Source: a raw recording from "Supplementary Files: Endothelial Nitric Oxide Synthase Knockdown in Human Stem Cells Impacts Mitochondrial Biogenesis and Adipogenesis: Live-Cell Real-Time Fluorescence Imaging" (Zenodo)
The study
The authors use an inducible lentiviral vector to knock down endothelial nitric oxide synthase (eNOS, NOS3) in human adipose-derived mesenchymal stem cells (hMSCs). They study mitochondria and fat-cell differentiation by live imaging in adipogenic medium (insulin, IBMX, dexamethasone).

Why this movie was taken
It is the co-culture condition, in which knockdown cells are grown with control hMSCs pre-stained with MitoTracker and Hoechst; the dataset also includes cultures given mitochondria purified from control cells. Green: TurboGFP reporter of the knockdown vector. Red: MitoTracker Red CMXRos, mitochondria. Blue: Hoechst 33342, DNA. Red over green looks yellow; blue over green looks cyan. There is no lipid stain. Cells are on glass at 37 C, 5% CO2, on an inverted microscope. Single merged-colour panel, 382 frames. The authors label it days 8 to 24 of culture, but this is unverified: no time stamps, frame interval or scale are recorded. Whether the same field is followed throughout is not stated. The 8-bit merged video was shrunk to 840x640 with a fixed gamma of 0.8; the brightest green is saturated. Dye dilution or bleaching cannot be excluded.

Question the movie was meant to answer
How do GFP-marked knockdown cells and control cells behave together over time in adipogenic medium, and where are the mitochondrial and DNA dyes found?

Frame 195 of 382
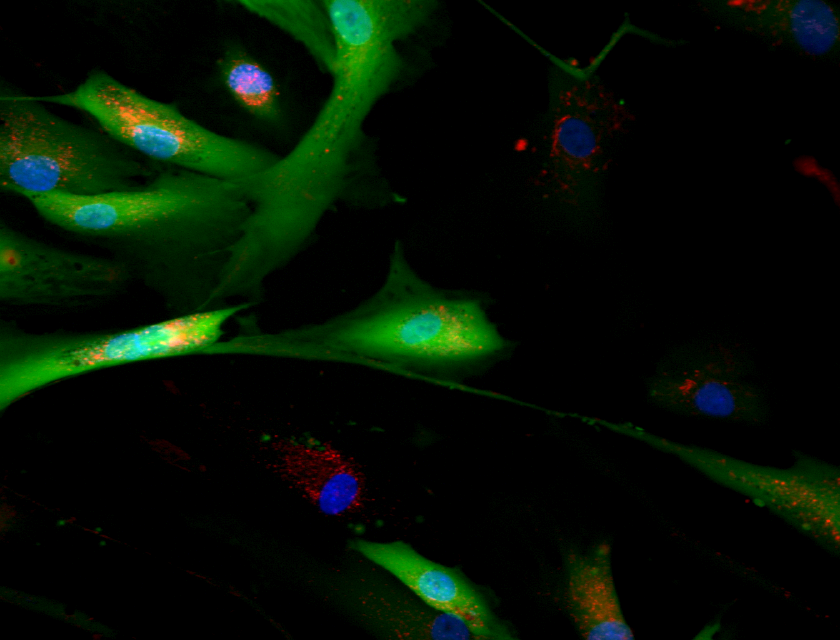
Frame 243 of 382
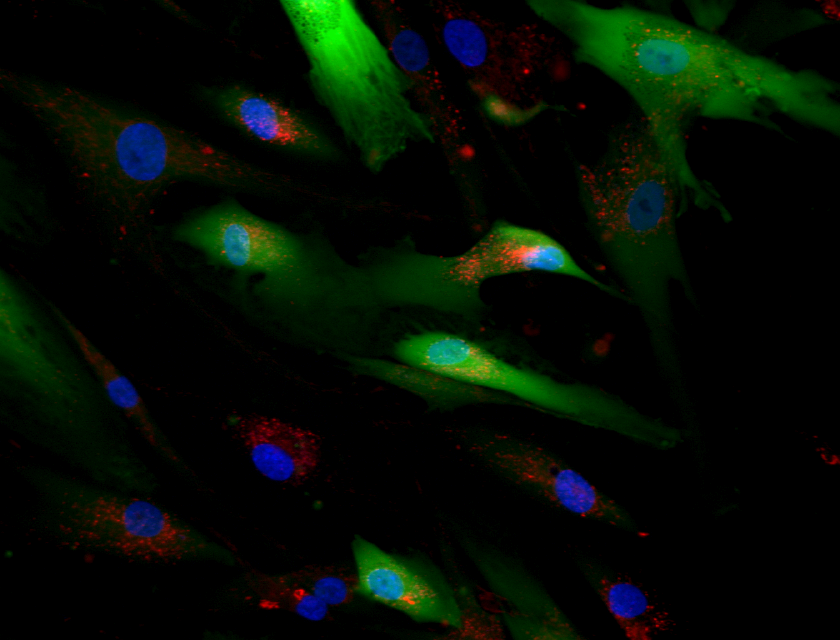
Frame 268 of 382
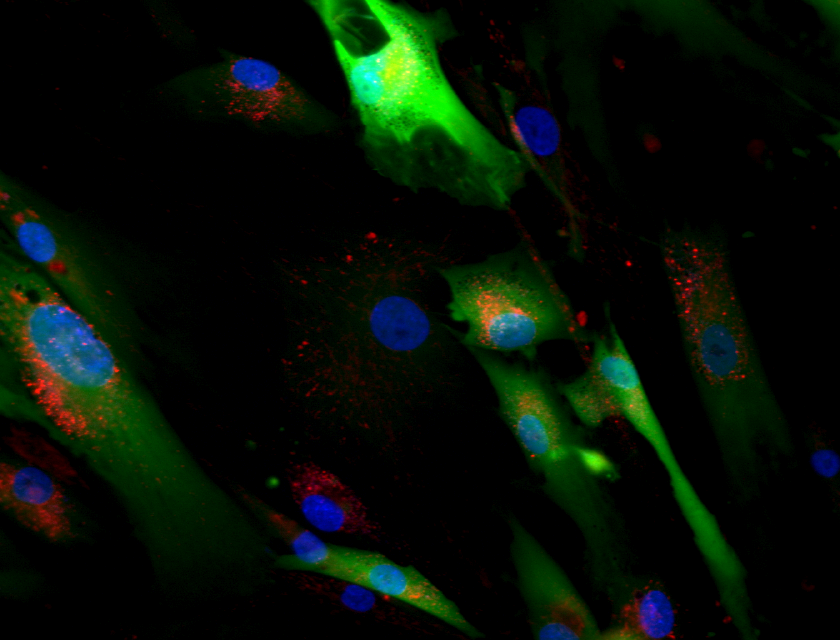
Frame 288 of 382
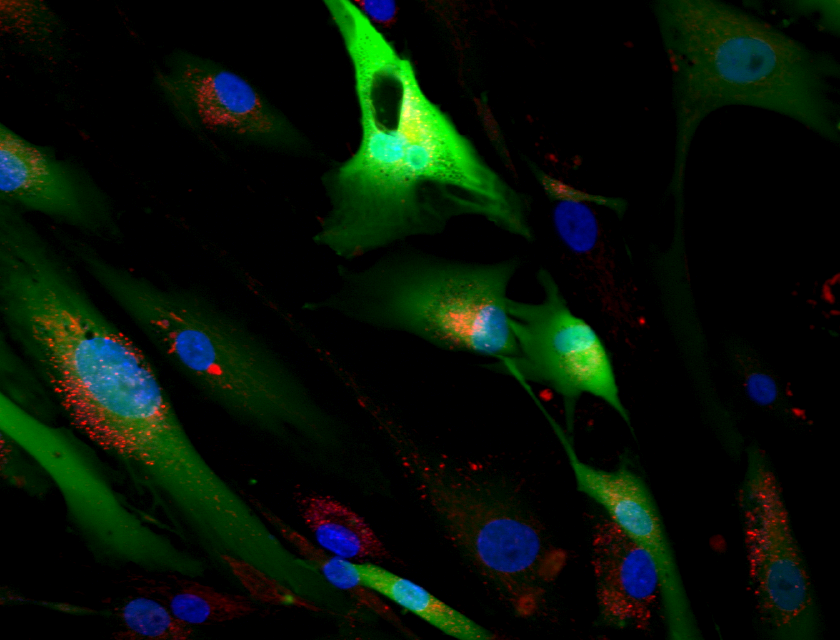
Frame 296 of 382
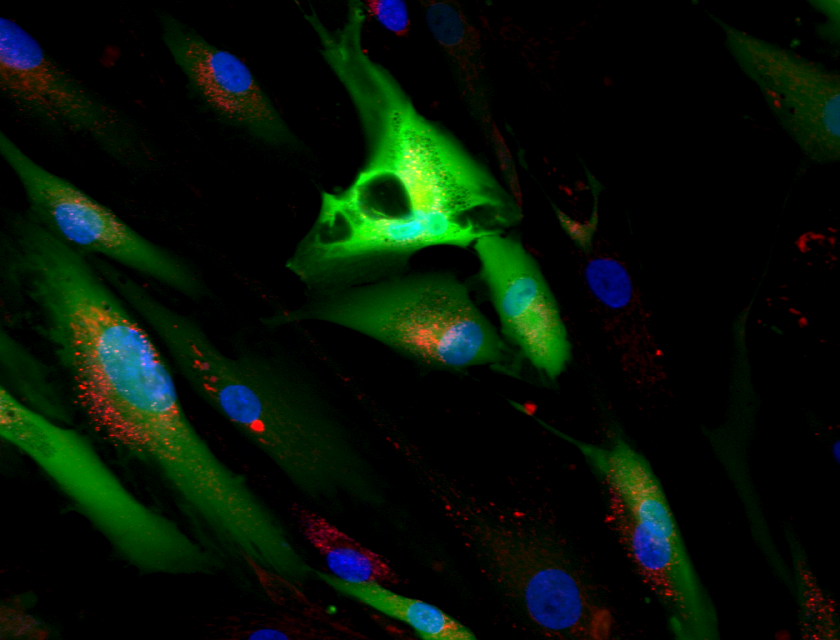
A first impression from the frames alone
Some late knockdown cells look richer in MitoTracker than nearby control cells. Seen: several knockdown cells carry dense perinuclear MitoTracker (207-316), and the large-nucleus cell has a thick shell of it, while nearby control cells such as the large-nucleus one (251-288) are dim. The background says the control cells were pre-stained. Inference: if knockdown cells were not stained directly, simple equal sharing would not make recipients brighter than donors. Leaked dye could concentrate in cells with higher mitochondrial potential or mass, knockdown cells could have been stained too, or thicker cells could simply look brighter. Loss of NO restraint on respiration is a possible but untested reason for higher potential. TurboGFP bleed-through could add haze but would not readily make separate puncta.

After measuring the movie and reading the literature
Green cells were already dyed at the start
Late in the film most green knockdown cells look richer in mitochondrial dye than non-green neighbours, but the seven green cells that could be measured in frame 1 were already dyed in both mitochondria and nucleus, so the film cannot show that this dye came from control cells or that losing eNOS caused the difference.

The deciding controls are missing: no scrambled-vector co-culture, no image of undyed knockdown cells, no genetic donor tag, no exposure record and no second movie. What follows concerns one field.

The reader's observation holds as a tendency. In frames 195-316 perinuclear red is 15.9 in 14 green-positive tracks and 4.7 in 16 green-low tracks. In nine snapshots, positives exceed the low median in 53 of 60 cell-frames, but exceed every low cell in only 29 of 60; at frame 300 the ratio is just 1.13. One non-green cell is as rich as the green median, and unpooled detections with a stricter gate show no excess in frames 150-220. The video's clipped black level inflates the ratio: restoring a small offset cuts snapshot ratios from 1.13-3.18 to 1.11-2.36, keeping the sign. Green bleed-through is small except at saturation. The difference emerges around frames 120-150; earlier it is small or inconsistent, with frame 60 already favouring positives.

The first frame undermines the premise. In 7 of 7 measurable green cells, red already forms filamentous networks and the nucleus holds Hoechst, comparable with 7 green-low cells. A border nucleus with faint green is an exception. The paper states 100 knockdown cells per control. It is hard to see so few donors filling these networks, and transferred mitochondria would not dye nuclei. I infer direct staining, or dye leakage before filming; Methods do not settle which. The many green-low cells also fit 100:1 poorly, so they cannot be assumed to be controls.

The cause of the late difference is untested. Red is more perinuclear in green cells (0.82 vs 0.64), so packing and perhaps thickness contribute, though a wider sum still differs 2.4-fold. Following individual cells after frame 60, red rose in 11 of 19 positive and 5 of 8 low tracks, so cell behaviour over time does not separate the classes; heterogeneity and turnover of cells in view fit better. Against simple dye retention, mean red of the field doubles between frames 207 and 380. Division could contribute, but Hoechst differs less than red. Release of respiration from NO has no supporting test here, and the paper reports poorly stained knockdown mitochondria.

The paper describes red in green cells as transferred mitochondria, without numbers. That MitoTracker can move without mitochondria is published (PMC10917768; PMC13030966). What remains is a caution specific to this film: red in these green cells cannot be read as transfer.

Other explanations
- Dye dilution by division in low cells (about 12%). For: median red of low tracks falls 8.7 to 4.3 over the film. Against: only 3 of 8 long low tracks failed to rise; Hoechst is 1.4x higher in positives (p 0.03) in 195-316, in the predicted direction but smaller than red, and not different at 317-382 (p 0.38).
- Higher mitochondrial mass, potential or dye re-uptake in positive cells (about 20%). For: median of positive tracks rises 8.4 to 16.7; 11 of 19 rose individually, and field red rises. Against: low tracks rose as often (5 of 8). Adipogenic hMSCs gain mitochondrial mass but lose potential (PMC3800007).
- Loss of NO restraint through knockdown (about 3%, counted within the previous rival). No scrambled-vector cells; little difference early although GFP is on; paper reports poor staining in knockdown cells. Not tested.
- TurboGFP bleed-through (about 3%). Low floor at non-saturated green, near-equal red in early bright green cells; adds haze in saturated cells.
- Exposure or contrast change alone (about 5%): scales both classes alike, so cannot create the sign, but with clipping can enlarge the ratio.
- GFP-low cells may not be controls: 7 of 14 measurable nuclei in frame 1 fit 100:1 seeding poorly; silenced knockdown-line cells are possible. A labelling problem rather than a cause.

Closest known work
- PMC7914526 (opened): source; same movie, red-in-green read as transfer. Differs: no quantification, no late green excess.
- PMC10917768 (opened, passages): MitoTracker Red passes between cells and is an unreliable stand-in for mitochondrial transfer. Nearest on the caveat. Differs: other cells, no knockdown.
- PMC13030966 (opened, passages): CMXRos passes from astrocytes to neurons independently of mitochondria, also through conditioned medium. Same caveat, other cells.
- PMC3800007 (opened, passages): adipogenic hMSCs gain mitochondrial mass, lose potential; no eNOS or co-culture.
- PMC3395247 (search opening only): NO and cytochrome c oxidase.
Left as new: only that in this film 7 of 7 measurable green cells are already dyed in frame 1, and the uneven late red difference.

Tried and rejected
- Bleed-through as main cause: floor by green bin, floor-corrected repeat.
- Few outliers: without 3 brightest positives, 13.3 vs 4.7.
- One class cut-off: five cut-offs keep the sign in 195-316; at 150-220 with green <6 only 2 low tracks, not significant.
- Clipping as sole cause: sign survives adding back an offset, size shrinks.
- Perinuclear packing alone: 70 px sum still 2.4x.
- Hard cuts: no frame pair above a mean difference of 8.
- My first draft cited selected tracks as falling; counting all gave 11 of 19 positive and 5 of 8 low tracks rising after frame 60. Likewise early: GFP-positive track 11 rose (136k to 154k, frames 1-129) while tracks 1, 2, 5 and 12 fell.
- Puncta shape: threshold-dependent, not used.
- Searches 17 and 26 found no paper on eNOS loss raising CMXRos in MSCs.

